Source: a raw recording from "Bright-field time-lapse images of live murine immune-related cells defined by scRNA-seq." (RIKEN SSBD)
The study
Single live mouse cells were filmed in bright field (Nikon Ti2-E, 20x objective), then isolated by an automated cell picker and profiled by single-cell RNA sequencing, which gave each cell its type. One set covers three cell lines (T cell, leukemia, hematopoietic progenitor); the other covers primary peripheral blood mononuclear cells (CD4+ T, CD8+ T and B cells).

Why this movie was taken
It is one of many single-cell recordings, made so that label-free images can be paired with a sequencing-defined type; it was not chosen for an event. The target is a primary blood B cell; any other cell in view is of unknown type. No treatment, stimulus or control is recorded; medium, temperature and substrate are unknown. There is one greyscale transmitted-light panel at one focal plane, with no fluorescent marker; brightness is optical contrast and depends on focus. 30 frames, 1 min apart, 0 to 29 min. The field is 32 x 32 µm, enlarged 4x to 0.08 µm per pixel, with fixed contrast and no frames dropped or averaged. The crop appears re-centred on the cell in each frame (inferred), so travel across the dish cannot be measured and surrounding objects may shift with the crop.

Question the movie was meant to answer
No specific question is recorded. What can be asked: do the cell's outline, size, internal texture or surroundings change over 29 min, and could any change be due to focus or re-centring?

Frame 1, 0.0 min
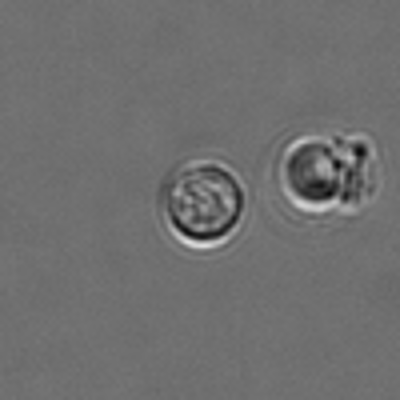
The target is a primary mouse B cell, typed by its transcriptome after filming. In other work, resting blood B cells are small, quiescent lymphocytes: a nucleus packed with condensed chromatin nearly fills the cell, leaving a thin shell of cytoplasm with few mitochondria. Cortical actin under the membrane keeps an unstimulated cell round, while antigen or chemokine can make it spread, ruffle or polarise. No stimulus is recorded here, so the movie tests whether the cell holds its shape, size and internal texture for half an hour before picking.

The B cell now looks intact and unpolarised. Its outline is nearly circular, about 6 µm across, as expected for a resting lymphocyte, with no protrusion, bleb or spread lamella. The mottled interior probably combines chromatin clumps, nuclear edge and organelles, which unlabelled bright field cannot separate, and its contrast depends on focus.

A neighbour of unknown type lies about 3 µm away, without visible contact. It has a smooth, rounded body joined to a cluster of dark granules and small lobes. That could be a dying cell shedding blebs, a cell carrying debris or platelets, or a polarised cell with a granular rear; one frame cannot decide, but whether the cluster moves or changes will help.

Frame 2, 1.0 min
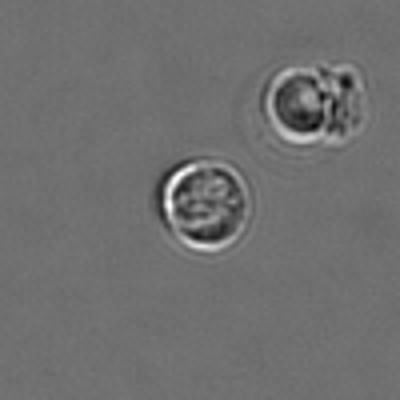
The B cell has probably been carried and turned as a loosely attached body, rather than crawling. It and its neighbour shifted by about 6 µm relative to each other in one minute, and the gap between them widened from about 3 to 5 µm. The faint background texture of the dish stayed in register with the neighbour, so the B cell is the one that travelled. The neighbour kept its orientation and internal pattern while the B cell's mottling rearranged, so the B cell most likely rolled or drifted. Motile lymphocytes can reach such speeds in tissue, but they usually polarise with a front and a trailing uropod; this cell is nearly round in both frames, though a brief shape change between them could be missed.

The B cell's rim turned from mostly dark to bright. Because the neighbour's contrast changed much less, the B cell itself probably changed height or tilt, so its altered texture is not evidence of chromatin or organelle remodelling.

The neighbour's granular cluster stayed attached and similarly arranged, which weakens vigorous blebbing but leaves quiet late death or attached debris possible.

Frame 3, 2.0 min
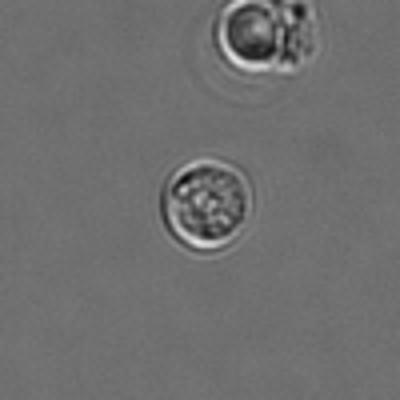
The B cell keeps its rounded form while being displaced again, which fits a loosely attached lymphocyte rolling or drifting better than one crawling. It moved about 7 µm this minute, and the gap to its neighbour grew from roughly 4–5 to 7 µm. The neighbour again stayed in register with the dish's faint background and kept its orientation, while the B cell's interior rearranged: a dark patch beside a bright spot now lies against one edge, and finer mottling fills the centre. Rotation probably brought a different side of the nucleus and thin cytoplasm into view, though a height change could do the same; the patch cannot be identified as an organelle or chromatin clump.

Repeated movement at this speed keeps active migration possible, but no leading edge or uropod is visible. A gentle flow or tilt that moves this cell past a better-anchored neighbour would explain the one-sided movement. The visible part of the neighbour's granular cluster remains attached and similarly arranged, with no sign of active blebbing.

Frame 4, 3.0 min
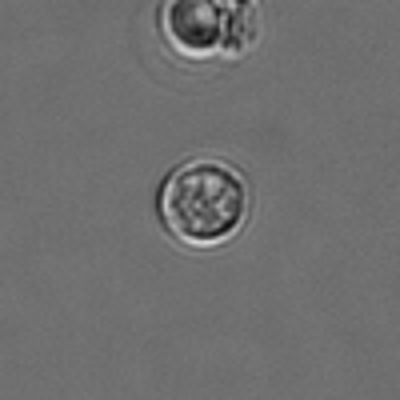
The B cell travels another 4.5 µm or so, less than in the two previous intervals. A faint smudge between the two cells shifted within the re-centred crop by the same amount as the neighbour, as did the fine background texture, so the neighbour stayed still on the dish.

The B cell moved mostly sideways past the neighbour, toward its granular side, so their separation barely grew. It stayed round and about 6 µm across, and the dark edge patch and adjacent bright spot disappeared as new mottling appeared. Rolling without slipping over this distance would turn such a cell by roughly 90°, enough to expose another face of its nucleus and cytoplasm, though a height change remains possible. With no front or uropod visible, passive rolling or drift past a better-anchored neighbour still fits best, but weakly polarised crawling is not excluded.

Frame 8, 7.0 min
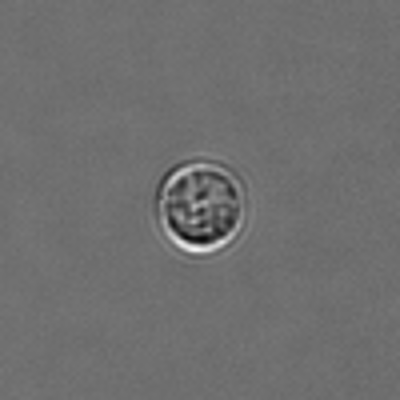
The B cell keeps travelling without adopting a crawling shape, so passive rolling or drift still fits best. Measured against the dish's faint background texture it moves 4 to 7 µm each minute, about 21 µm in four minutes along a nearly straight line, and by 5 min it has left its neighbour outside the re-centred view. Such straightness in a round cell suggests a steady push by flow or tilt. In other recordings of this set, three cells, including a CD4+ T cell, travel in almost the same direction at 8–10 µm per minute, while two irregular, shape-changing cells stay in place; a shared drift explains this better than independent crawling.

The mottling rearranges every minute, including a compact dark spot beside a bright one at 6 min that is no longer recognisable a minute later. Turning would bring different parts of the nucleus and thin cytoplasm into focus, although organelle motion or a height change could contribute. The rim looks slightly uneven at 4–5 min but is smooth again by 6 min, giving no sign of a lasting protrusion. The cell remains round and about 6 µm across, with no visible spreading, blebbing or swelling.

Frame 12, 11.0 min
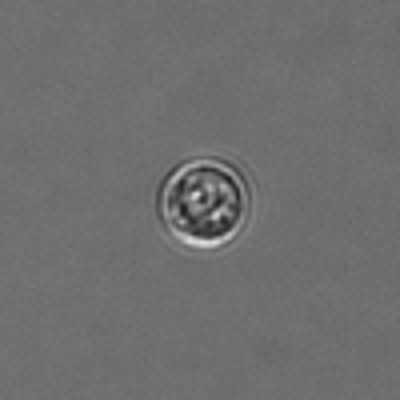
The B cell stays compact and unpolarised while it is still carried along, covering about 22 µm in these four minutes in the same general direction. Its interior is re-presented from minute to minute, and travel over this distance makes turning of the whole cell a likely cause. Turning is not proven by the texture alone: in another recording, a CD8+ T cell that stays in place also shows new mottling every minute, so internal motion, tilting on the spot or small focus shifts can do the same. The rim stays bright with similar contrast throughout, so a large height change is a weaker explanation.

At 9 min the cell is slightly oval, with one blunt shoulder, and it is nearly round again a minute later. That could be a brief cortical deformation, or a slightly non-spherical cell seen from another side; it did not develop into a front or uropod.

A bright spot beside a dark one near the centre at 11 min recalls earlier pairs, but cannot be identified as the same structure. The cell remains about 6 µm across, without blebs, swelling or spreading.

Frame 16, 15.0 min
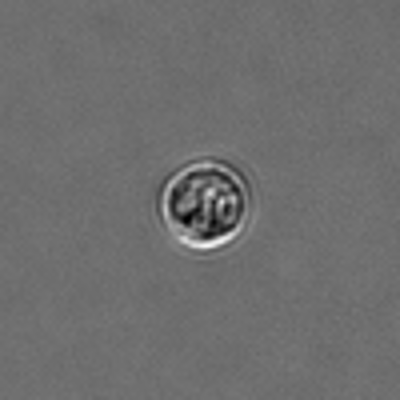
The B cell remains a compact, unpolarised lymphocyte while its drift quickens slightly, from about 6.5 to 9 µm per minute, still in one direction. It is probably turning as it goes. Its width holds at 6–7 µm including the rim, with no lasting spread, swelling or bleb. The interior goes from fine mottling at 12 min to a bright–dark pair at 13 min, scattered grains at 14 min, then elongated streaks and a dark patch near the edge at 15 min.

The brightest arc of the rim stays on the same side throughout. A membrane cap or organelle cluster should turn with a rotating cell, and the stationary neighbour earlier had its bright arc on that same side, so this arc is more likely set by the optics than by polarity.

Beside the 15 min patch the rim is thinner and the outline slightly flattened. One possibility is that the off-centre pocket of cytoplasm, where lymphocytes often gather centrosome, Golgi and mitochondria, has turned into view; a brief cortical deformation or small focus shift is also possible.

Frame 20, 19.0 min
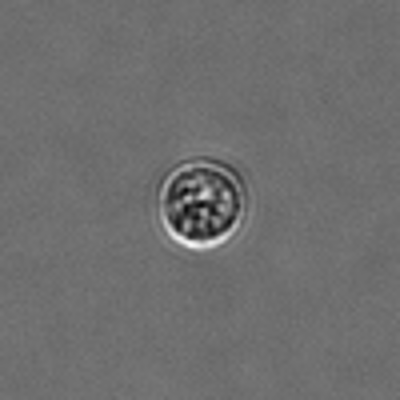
The B cell is still being carried along, by 6 to 9 µm each minute, and probably turns as a whole; at 17 min it may briefly have shown its internal layout side-on. A broad, rounded, mottled area bounded by a dark crescent then sat off-centre, leaving a small pocket of bright and dark grains against one edge. This would fit a nucleus pushed aside by the cytoplasm holding the centrosome, Golgi and mitochondria. It modestly strengthens the idea that such a pocket had turned into view at 15 min, when the patch lay on the same side, but without a nuclear or organelle marker it stays a guess.

The arrangement did not last: a compact dark spot lay near the edge at 16 min and a similar one deeper inside at 18 min, and by 19 min grains were scattered throughout. The two spots cannot be shown to be one structure. The flattening at 15 min was gone a minute later, and the cell stayed round and about 6.5 µm across, with no lasting polarity, blebbing or swelling. Small focus changes could still contribute to the changing texture.

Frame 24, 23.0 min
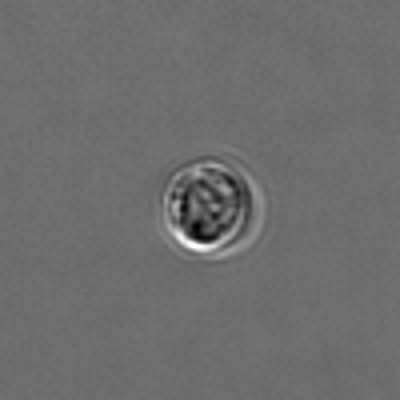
The B cell has now changed its surface for the first time beyond brief deformations, raising a smooth, clear bulge on the side facing its travel. It is round at 20 min. At 21 min a very faint arc appears just outside it, by 22 min a distinct crescent extends nearly 2 µm beyond the rim, and at 23 min a similar crescent lies about 60° further round, still on the forward side.

A large bleb probably fits best: membrane lifts off the actin cortex and fills with fluid cytoplasm, excluding organelles. The crescent lacks grains, and the original rim persists beneath it. A thin lamella is possible, as is a transparent vesicle or ghost cell partly underneath.

Blebs can form at the front of migrating lymphocytes, as in T cells short of Arp3 (PMC7028084). Here the cell was already moving about 11 µm per minute before the arc appeared and about the same afterwards, so the bulge shows no sign of driving it. Rolling without slip at that speed would turn the cell about half a turn each minute and carry a bleb to the rear; sliding, a bleb trailed downstream by flow, or successive blebs fit better. Stress or early death remains possible.

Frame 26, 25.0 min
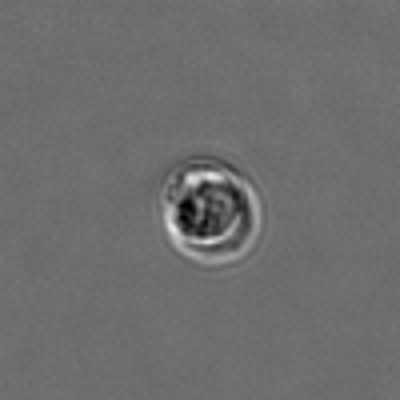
The B cell's clear bulge has spread from a one-sided cap into a broader zone around much of the mottled body, while the cell travels another 19 µm. At 24 min the crescent stays on the forward side with a sharper edge. By 25 min the outer boundary measures about 7 by 8.5 µm, and the mottled part looks slightly smaller, near 5 µm against about 5.5 µm a minute earlier, a difference close to the measuring uncertainty. Fine grains now lie between the two on the rear side, so the outer line is more likely the cell's own membrane than a separate vesicle or ghost cell beneath it.

The bleb could be enlarging, with fluid cytoplasm separating the membrane from a denser core of nucleus and organelles, or the cell could be swelling with water. A bleb tilted over or under the body would also look more concentric, so a volume increase is not proven. The crescent and a dark interior patch shift slightly in the same rotational sense, but free rolling over this distance would have turned the cell far more, so sliding is likelier. Stress or early death becomes more plausible, but the outer edge looks continuous, with no visible rupture.

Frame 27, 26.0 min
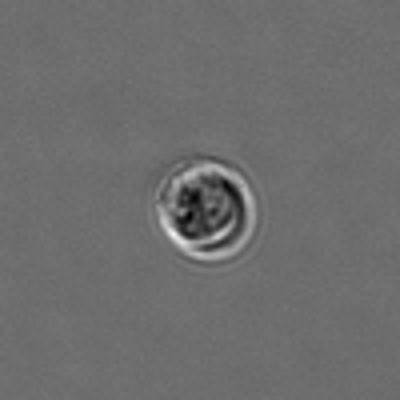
The B cell holds its new two-part layout instead of pulling the bulge back in, and its expansion pauses this minute. The outer boundary rounds up to about 8 by 8 µm, enclosing roughly the same area as before, so continuous fast swelling is not supported. The clear crescent persists on the forward side and now reaches further along one flank of the dense body. In other cells, a bleb typically expands for 10–30 s and is pulled back over 1–2 min as a contractile cortex reforms inside it (PMC4632591). A clear zone visible since 22 min therefore suggests slow or failed cortical repair, or retained water, although successive blebs could look similar.

The interior is partly recognisable from the previous frame: dark clumps stay on one side and a paler rounded area on the other. The cell nevertheless moved about 9 µm, which rolling without slip would turn into more than a third of a rotation, so it is probably sliding or floating along. The dark patch now looks like several clumps, which could be chromatin or organelles rearranging, or a small tilt or focus change. The fine grains outside the core are no longer distinct. Stress or early death remains plausible, but no rupture or fragmentation is visible.

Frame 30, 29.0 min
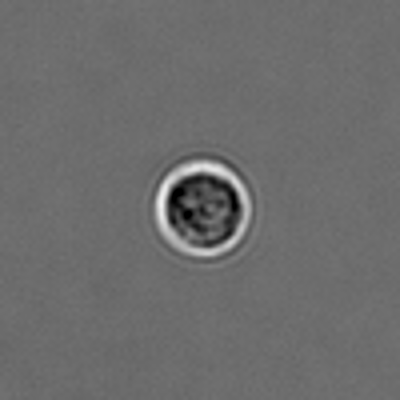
The B cell loses its two-part layout and becomes a single sphere again within about two minutes, apparently by the dense interior filling the clear zone. At 27 min the inner boundary fades to a short arc, while a thin fringe about 1 µm wide remains on the rear flank. By 28 min the arc is gone and only a faint trace of fringe persists. At 29 min mottling fills a smooth outline. The cell keeps drifting forward throughout, at 8 to 11 µm per minute, as it did before the bulge.

In other blebbing cells, a new cortex forms beneath the lifted membrane while the old one is degraded (PMC12699424). That probably happened here, with the dense interior moving forward into the bleb and surplus membrane drawn in at the rear, although a bleb turned beneath the body could look similar. This weakens the idea of failed cortical repair.

The dark interior ends about 5.9 µm across, against 5.8 µm before the bulge. The rim is wider, brighter and more even all round, which a height or focus change would produce, so lasting swelling is not shown. There is no rupture or fragmentation; viability remains unknown.

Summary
A resting blood B cell is typically a small sphere, with a dense nucleus nearly filling it and cortical actin holding the membrane taut. This cell stayed round and unpolarised for most of the movie while it travelled across the dish. Measured against the dish's faint background texture, it covered about 220 µm in 29 min along an almost straight line, at about 5 µm per minute at first and 10 µm per minute later. Three other cells in the set, one of them a CD4+ T cell, moved in nearly the same direction at 8–10 µm per minute, while two shape-changing cells stayed put. The B cell was therefore probably a loosely attached body carried by flow or tilt, rather than crawling.

At 21 min a faint arc appeared outside the cell, and by 22–23 min it was a clear crescent on the forward side, probably a large bleb where membrane had lifted off the cortex. The clear zone spread around the dense body by 25 min, stopped expanding at 26 min and disappeared by 28–29 min. Cytoplasm probably filled the bleb while a new cortex formed beneath it, but no marker shows this. The cell ended as one sphere, without visible rupture; its viability is unknown.

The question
Partly answered. The outline changed: it was nearly circular at 0–20 min apart from brief deformations (9, 15 min), two-layered at 22–26 min and round again at 29 min. Focus alone would not readily produce the one-sided crescent at 22–24 min.

Lasting growth is not shown. The dark interior is about 5.9 µm at 29 min, as at the start; only the rim is wider and brighter, which height or focus could explain.

Texture changed every minute, but turning, internal motion and focus cannot be separated: a CD8+ T cell that stayed in place in another recording changed its mottling just as completely. Surroundings changed because the B cell left its stationary neighbour (0–5 min). Re-centring hides travel from the eye, but the background still records it.

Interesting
1. The B cell made one large clear bulge that lasted several minutes and was then absorbed (21–29 min). It lay on the forward side from 22 to 26 min although free rolling at 8–11 µm per minute would have carried it round. It could be a bleb resolving by cortical repair, a stress response, early injury, or a brief attempt to polarise; speed was already as high just before it appeared, so it did not visibly drive the cell. I am fairly confident of the bulge, less so of its being a bleb, and unsure of the cause. Film membrane and F-actin reporters with annexin V and a viability dye, and vary osmolarity, illumination and myosin inhibition.

2. The B cell's drift was straight, shared in direction with cells in other recordings, and roughly doubled in speed. I am confident it travelled and fairly confident the movement was passive; whether the cell rolled, slid or floated is open. Rising speed could mean stronger flow, weaker adhesion or a cell sitting higher. Compare with beads and fixed cells in the same dish, and use nuclear and centrosome labels to follow turning.

3. The neighbour kept a granular, lobed cluster on one side and held its place while in view (0–4 min). It could be quiet late death, attached platelets or debris, or a granular rear. I am confident the cluster stayed attached but cannot identify it. Annexin V, a platelet marker such as CD41 and a DNA dye would separate these.

